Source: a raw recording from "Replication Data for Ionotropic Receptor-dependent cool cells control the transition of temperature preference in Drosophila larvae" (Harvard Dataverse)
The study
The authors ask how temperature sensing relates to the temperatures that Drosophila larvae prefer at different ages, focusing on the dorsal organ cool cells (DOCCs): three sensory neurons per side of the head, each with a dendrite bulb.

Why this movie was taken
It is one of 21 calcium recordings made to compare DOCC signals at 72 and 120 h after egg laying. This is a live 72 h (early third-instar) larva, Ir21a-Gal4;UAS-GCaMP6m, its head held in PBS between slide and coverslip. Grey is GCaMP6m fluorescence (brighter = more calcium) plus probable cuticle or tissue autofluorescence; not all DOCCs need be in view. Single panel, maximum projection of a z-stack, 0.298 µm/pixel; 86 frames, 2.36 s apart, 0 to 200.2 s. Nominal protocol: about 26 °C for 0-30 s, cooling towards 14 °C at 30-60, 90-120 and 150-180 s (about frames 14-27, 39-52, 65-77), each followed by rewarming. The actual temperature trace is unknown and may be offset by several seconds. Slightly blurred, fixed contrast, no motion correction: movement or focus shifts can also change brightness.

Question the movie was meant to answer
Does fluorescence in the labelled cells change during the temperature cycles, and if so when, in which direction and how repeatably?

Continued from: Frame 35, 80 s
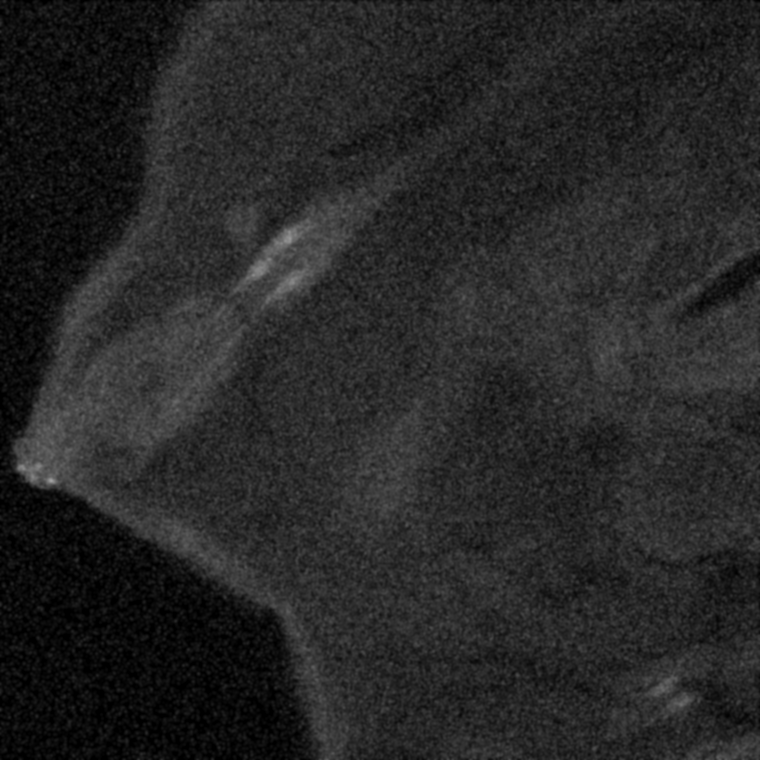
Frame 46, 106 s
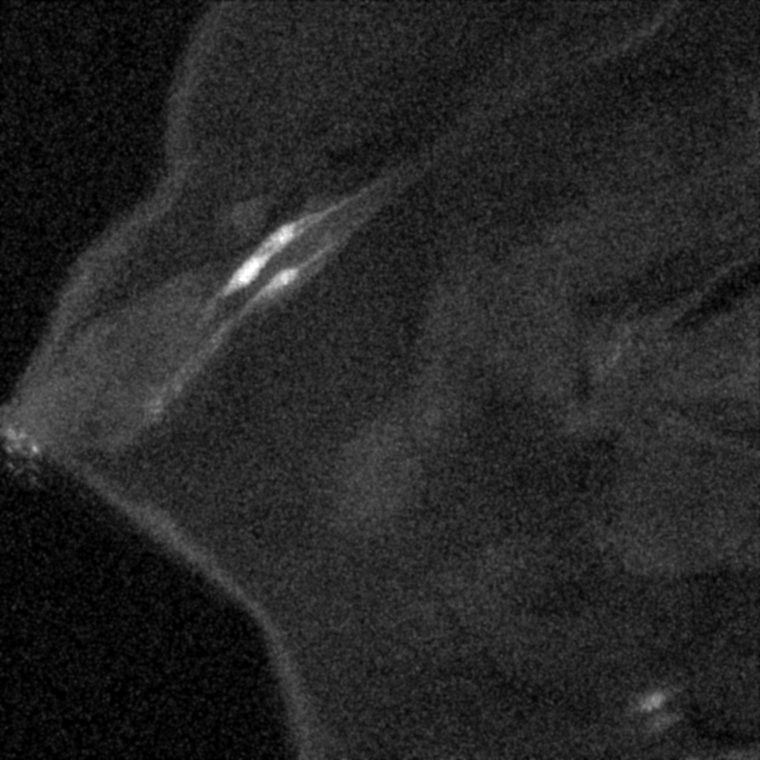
The cool cells first shut down further, then respond to a second cooling, so the calcium response repeats. By 90 s the nearer organ's somata almost merge with the surrounding spindle and the opposite pair is barely visible. This is clearly dimmer than in the opening hold, although the spindle itself is no dimmer, as expected if warming suppresses the cells' resting activity. It corrects the 80 s note: the fall was not finished, and the original spots were probably calcium-dependent GCaMP rather than fixed autofluorescence.

Calcium is still low at 94 s, then jumps by 97 s in two somata and their adjoining axons and dendrites, with the head fairly steady. The tipward third cell starts to rise by 99 s, is clearly lit only by 101 s and is the brightest by 106 s, while the other two slip slightly. It also joined last in the first cooling and ended that cooling brightest, which favours a real difference in threshold or kinetics and supports the probable B-type identity. The opposite organ rises too, and in the nearer organ one dendrite is traceable to its ending by 106 s.

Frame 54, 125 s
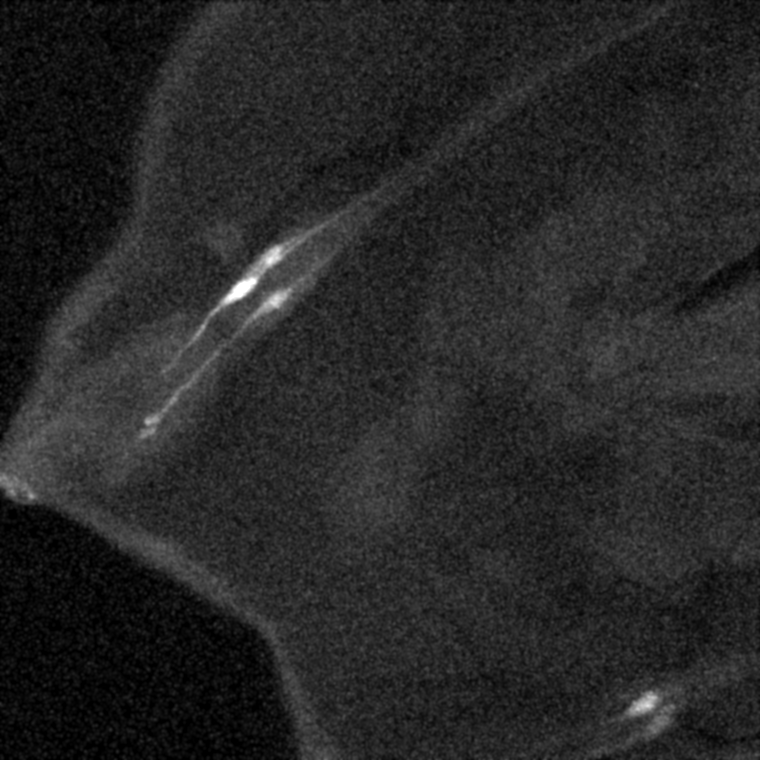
The cool cells hold their calcium high through the rest of the second nominal cooling and about 5 s into nominal rewarming, repeating the first plateau. Both cycles outlast the programmed turn, which again fits delayed rewarming at the head. The tipward cell stays brightest, at the top of the display range, so a modest decline in it would not show. The other two somata settle about 15% below their early peak by 108 s and then stay level to 125 s. That could be slight adaptation, but the organ shifted as it happened and focus could account for it. The tipward cell leads in both cycles, so lasting differences in excitability, calcium handling or GCaMP level are likely, though depth could contribute.

The dendrites sharpen from 108 s as the head steadies and drifts slowly, so this is partly reduced blur. The tipward cell's dendrite still fades before any clear ending. The paired bulbs persist at the end of the lower dendrite; perhaps dendrites of two cells run together there, but they cannot be separated.

In the opposite organ, both somata brighten by 125 s and their processes reappear, but its spindle appears too, so refocusing is a better explanation than fresh calcium entry.

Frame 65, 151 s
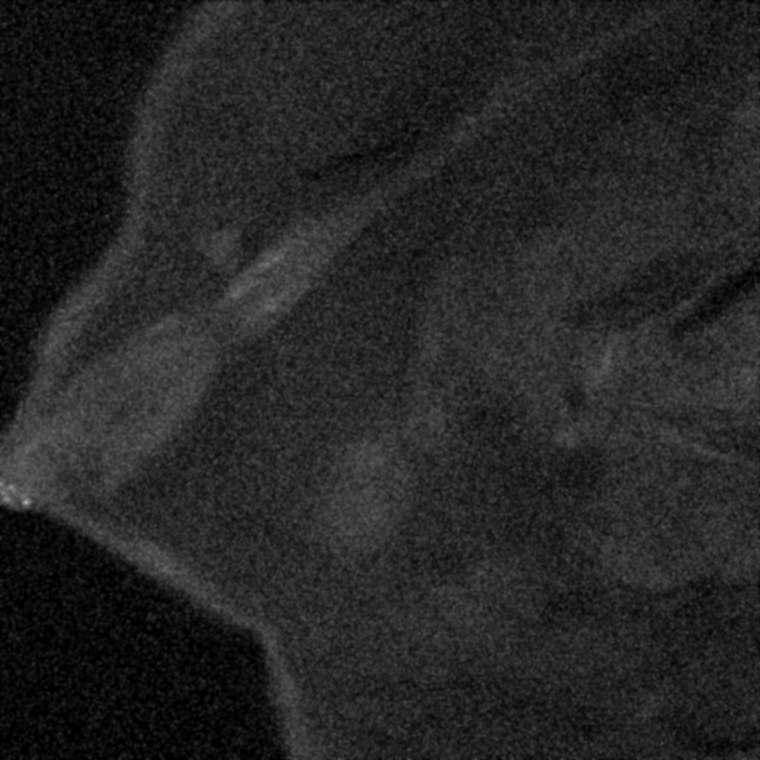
The cool cells switch off for a second time as rewarming takes effect, so deactivation repeats as well as activation. The two earlier-responding somata are already slipping at 130 s and have lost half their signal by about 132 s. The tipward cell follows about 2 s later, and by 141 s all three are little brighter than the spindle around them. The opposite organ falls with them. Half-fall comes about 12 s after the programmed turn, against about 15 s in the first cycle, so a lag at the head is still likely but is not constant. This time the head is fairly steady and the cuticle and tissue outlines stay clear, making real calcium loss more convincing than defocus.

The paired bulbs keep most of their brightness at 132 s, when the two earlier somata are already half down, and then fade by 134 s. The endings therefore do not clear calcium before the somata here, and their disappearance partly reflects such thin structures sinking into background. By 151 s only faint streaks remain, again below the opening baseline, consistent with suppression by warming. Nominal cooling has just restarted, with no response yet.

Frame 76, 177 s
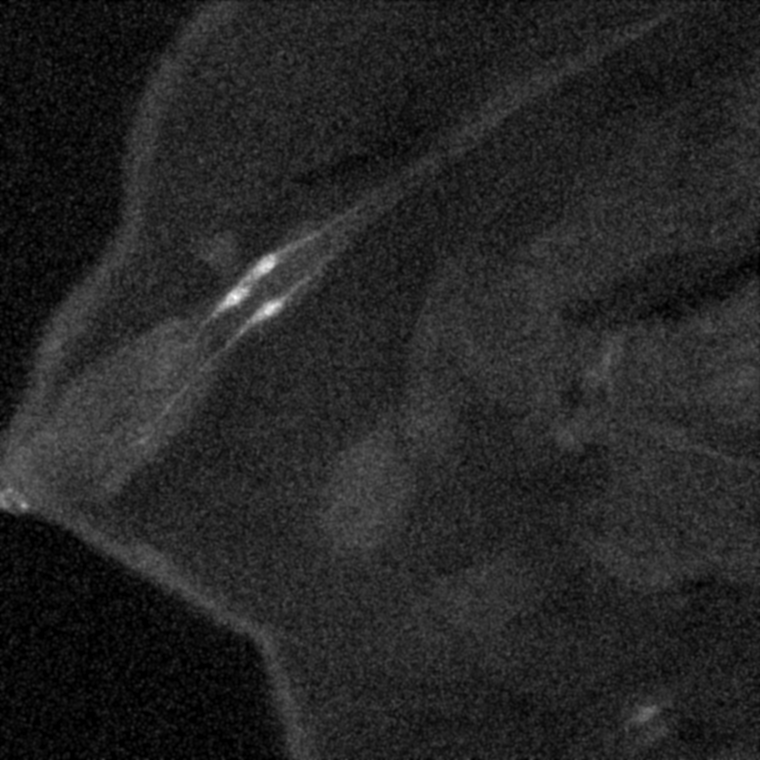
The cool cells respond to a third cooling, so calcium has now risen in all three cycles. It stays low at 155 s, and by 160 s two somata and their axons are bright. The tipward cell again joins later, faintly at 162 s and clearly by 165 s, supporting a higher threshold or slower kinetics. The head is nearly still and the cuticle unchanged, making this the cleanest evidence for real calcium entry.

Onset comes about 10 s after the programmed turn, against about 6 s in the second cycle and almost none in the first. The first cooling began from a steady hold, whereas the later ones probably had to reverse ongoing warming at the head.

From about 167 s all three cells hold a plateau with little decline. The tipward cell only matches its neighbour, so its top ranking in earlier cycles is less fixed than I suggested. The lower dendrite reappears thinly, but its paired bulbs are not distinct, perhaps through depth. The opposite organ lights up weakly, so the response is probably bilateral again.

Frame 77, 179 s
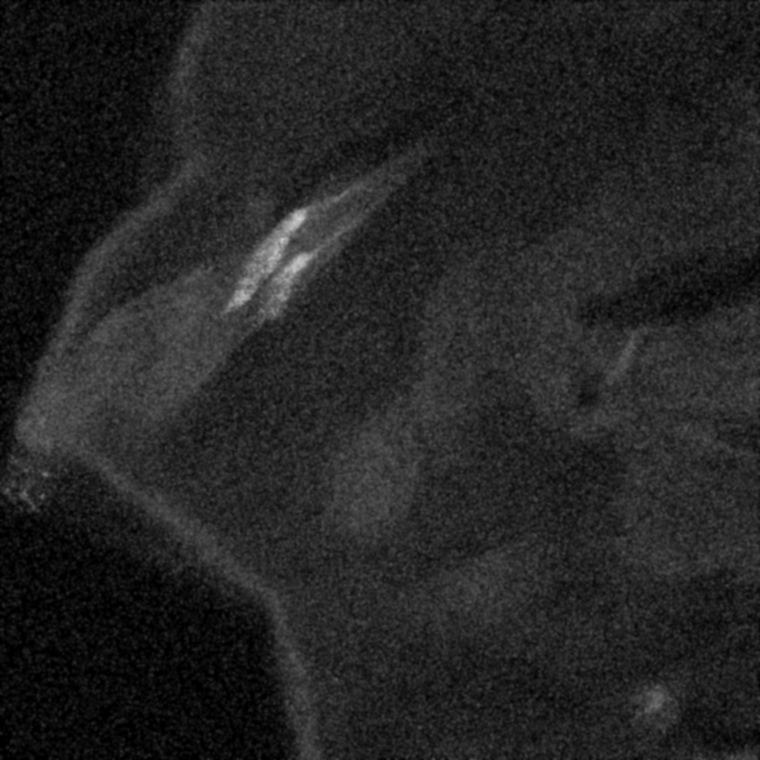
The cool cells stay active at the end of the third nominal cooling, but the larva's head contracts abruptly, so finer calcium changes cannot be read. The head tip and the nearer organ jump backward and sideways within one sampling interval, while deeper tissue and the opposite organ shift much less. That points to local muscle contraction pulling in the head tip more than to slippage of the whole animal. Similar jerks occurred during the opening warm hold, so this one need not be a response to cold.

The three somata smear into two broad streaks because the organ moved while the stack was being taken. Their slightly lower peak brightness and the loss of the lower dendrite therefore do not show deactivation, nor do the longer streaks show fresh calcium entry. The nerve also fades farther back, probably as it bends out of focus. The opposite organ's soma, less displaced, remains lit, supporting sustained activity on both sides. Rewarming is nominally about to start, with no sign of its effect yet.

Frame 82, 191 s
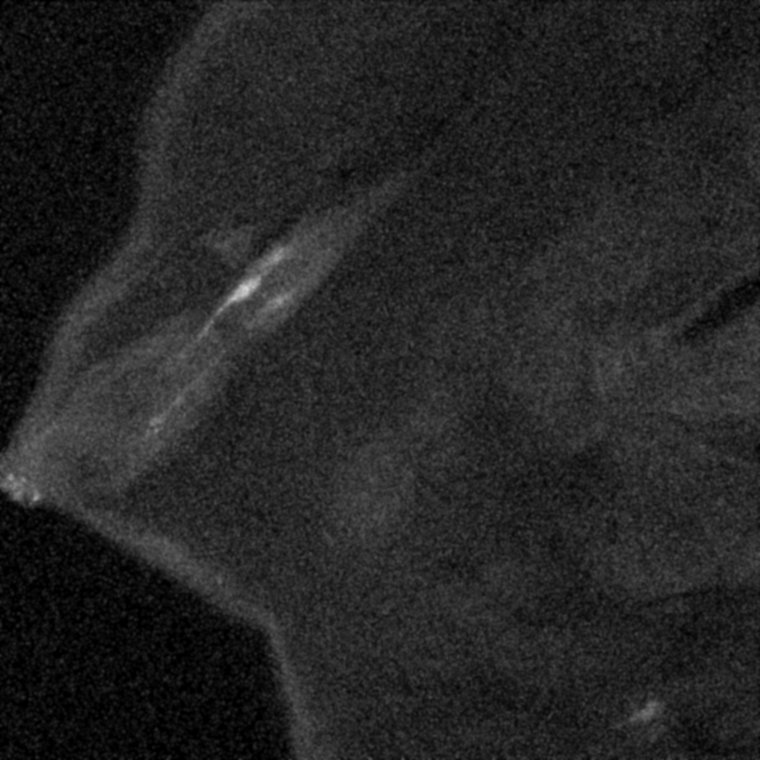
The cool cells begin switching off for a third time, about 6-8 s into nominal rewarming, so deactivation now appears in all three cycles. Within one sampling interval of the jerk the somata are compact again, confirming that the broad streaks at 179 s were movement and not a calcium change. The tipward cell returns brighter than before the jerk and again outshines the other two, which return a little dimmer. The opposite soma brightens too, and dendrites sharpen. A tilted organ explains this better than calcium entry during rewarming, so the cells' ranking partly reflects focus.

The lower soma and the one behind the tipward cell weaken together from 186 s and are faint by 188-191 s. The tipward cell stays bright until 188 s and dims clearly only by 191 s, still above baseline. It lagged in the second switch-off too, so it joins late on cooling and leaves late on warming, probably through slower kinetics or more calcium or GCaMP to clear. The opposite organ's soma also fades by 191 s. The head drifts, so focus could contribute, but cuticle and tip points persist.

The paired bulbs return at 184 s and are still visible at 188 s, fading alongside the two earlier somata. Again the endings do not clear calcium first.

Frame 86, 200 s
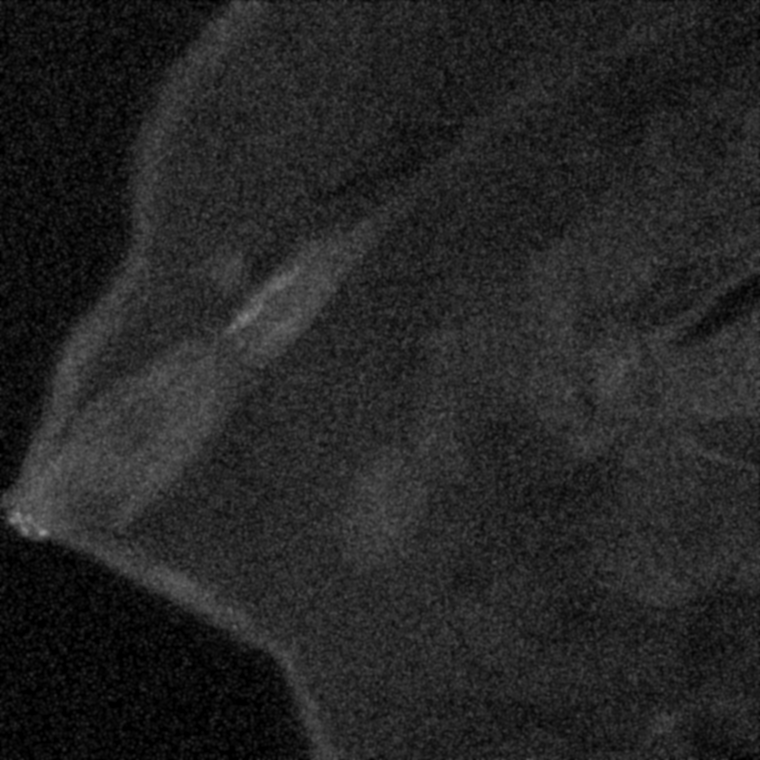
The cool cells complete their third switch-off, so calcium has now risen and fallen in all three cycles. The tipward soma dims step by step from 191 s, and by 200 s it and its neighbour leave only a weak streak. The lower soma merges with the spindle by about 198 s, and the opposite organ's soma fades in parallel to a trace. Warming probably closes the Ir-dependent conductance while pumps clear calcium. The head shifts slightly, but tip points and cuticle persist, so defocus is a poor explanation for the bilateral loss.

The lower dendrite and its endings fade together with the lower soma and are largely gone by 193 s; only the tipward cell clearly outlasts them. That gives no support to earlier clearance at the endings.

Half-fall in the two earlier cells comes about 9 s after the programmed turn, sooner than in the first and second cycles (about 15 and 12 s). The lag is thus systematic but shrinking, as if the head's true temperature cycle were shorter than the nominal 60 s, though the temperature there was not measured. By 196 s the two earlier cells again lie below their opening baseline, as after the previous cycles, consistent with suppression by warming.

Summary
The larva's dorsal organ cool cells turn falling temperature into an electrical and calcium signal. Other work shows that Ir21a, Ir25a and Ir93a are needed (PMC4851551, PMC5052030); depolarisation then probably brings in further calcium through voltage-gated channels. At the nominal warm hold (0-28 s) two cells rested at a modest baseline while the head moved. Calcium rose from 31 s and filled somata, dendrites and sensory endings, revealing bipolar neurons with axons joining a nerve. A third, tipward soma joined at about 40-42 s. Calcium stayed high to about 71 s, then fell by 80 s and further by 90 s. The cycle repeated, with a rise at 97 s, a plateau to about 128 s and a fall by 141 s, then again with a rise at 160 s, a plateau to about 184 s and a fall by 198 s. The opposite organ broadly followed. Each fall began after the programmed turn, probably because the head warmed late and pumps then cleared the calcium.

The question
Yes: fluorescence in the labelled cells rises around nominal cooling and falls after nominal rewarming, in all three cycles. The first raised frames are at about 31, 97 and 160 s (frames 14, 42 and 69), and half-falls come at about 75, 132 and 189 s. Resting cells at 0 and 151 s contrast with active cells at 35 and 68 s, while cuticle and tip points change little, so movement cannot explain the cycles. The lag of each rise after its programmed turn grows (about 0, 6 and 10 s) while the lag of each fall shrinks (about 15, 12 and 9 s), so the active period shortens from about 45 to 36 to 29 s. Three other 72 h larvae in the deposit show similar shortening, with half-falls at 71-75, 130-132 and 189-191 s, so the delivered temperature, more than this animal's cells, probably sets the timing. The movie answers direction and repeatability clearly, but timing and amplitude only partly: the temperature trace is unknown, focus varies and the brightest cell reaches the display ceiling. One larva at 72 h cannot show an age difference.

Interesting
The tipward cell joined last in all three cycles, by roughly 8-10 s in the first and 2-5 s in the others, and dimmed last in cycles two and three. In other work the most anterior of the three cool cells is the B-type, which responds more slowly and at lower temperature than the two A-type cells (PMC11459462), so it is probably that cell. Confidence is moderate to high for late onset, moderate for identity and for late offset, because its plateau is clipped. Motion-corrected, cell-by-cell traces with a co-expressed red reference and measured temperature would test this.

After every cycle the two cells visible at the start fell well below their opening level (compare 90, 151 and 196 s with 0 s), although the surrounding spindle did not dim; the three other larvae also dropped below their opening level. Warming may suppress resting activity, which A-type cells could well have at 26 °C because they can activate at about 32 °C (PMC11459462). Confidence in the drop is high, in its cause moderate, because bleaching could contribute. A red reference, a long warm hold after rewarming and electrical recording would separate these.

Calcium stayed high through each cooling, apart from a settling of about 15% in two somata early in the second. The cells may signal for as long as temperature falls, or GCaMP may saturate and hide adaptation; the display certainly clips the tipward cell in the first two cycles. Plateaus in the other two somata were also lower in later cycles, through bleaching, focus or a weaker stimulus. Confidence in the plateau is high for those two cells, in its cause low. Voltage imaging or a lower-affinity sensor during slow ramps and cold holds would distinguish these.

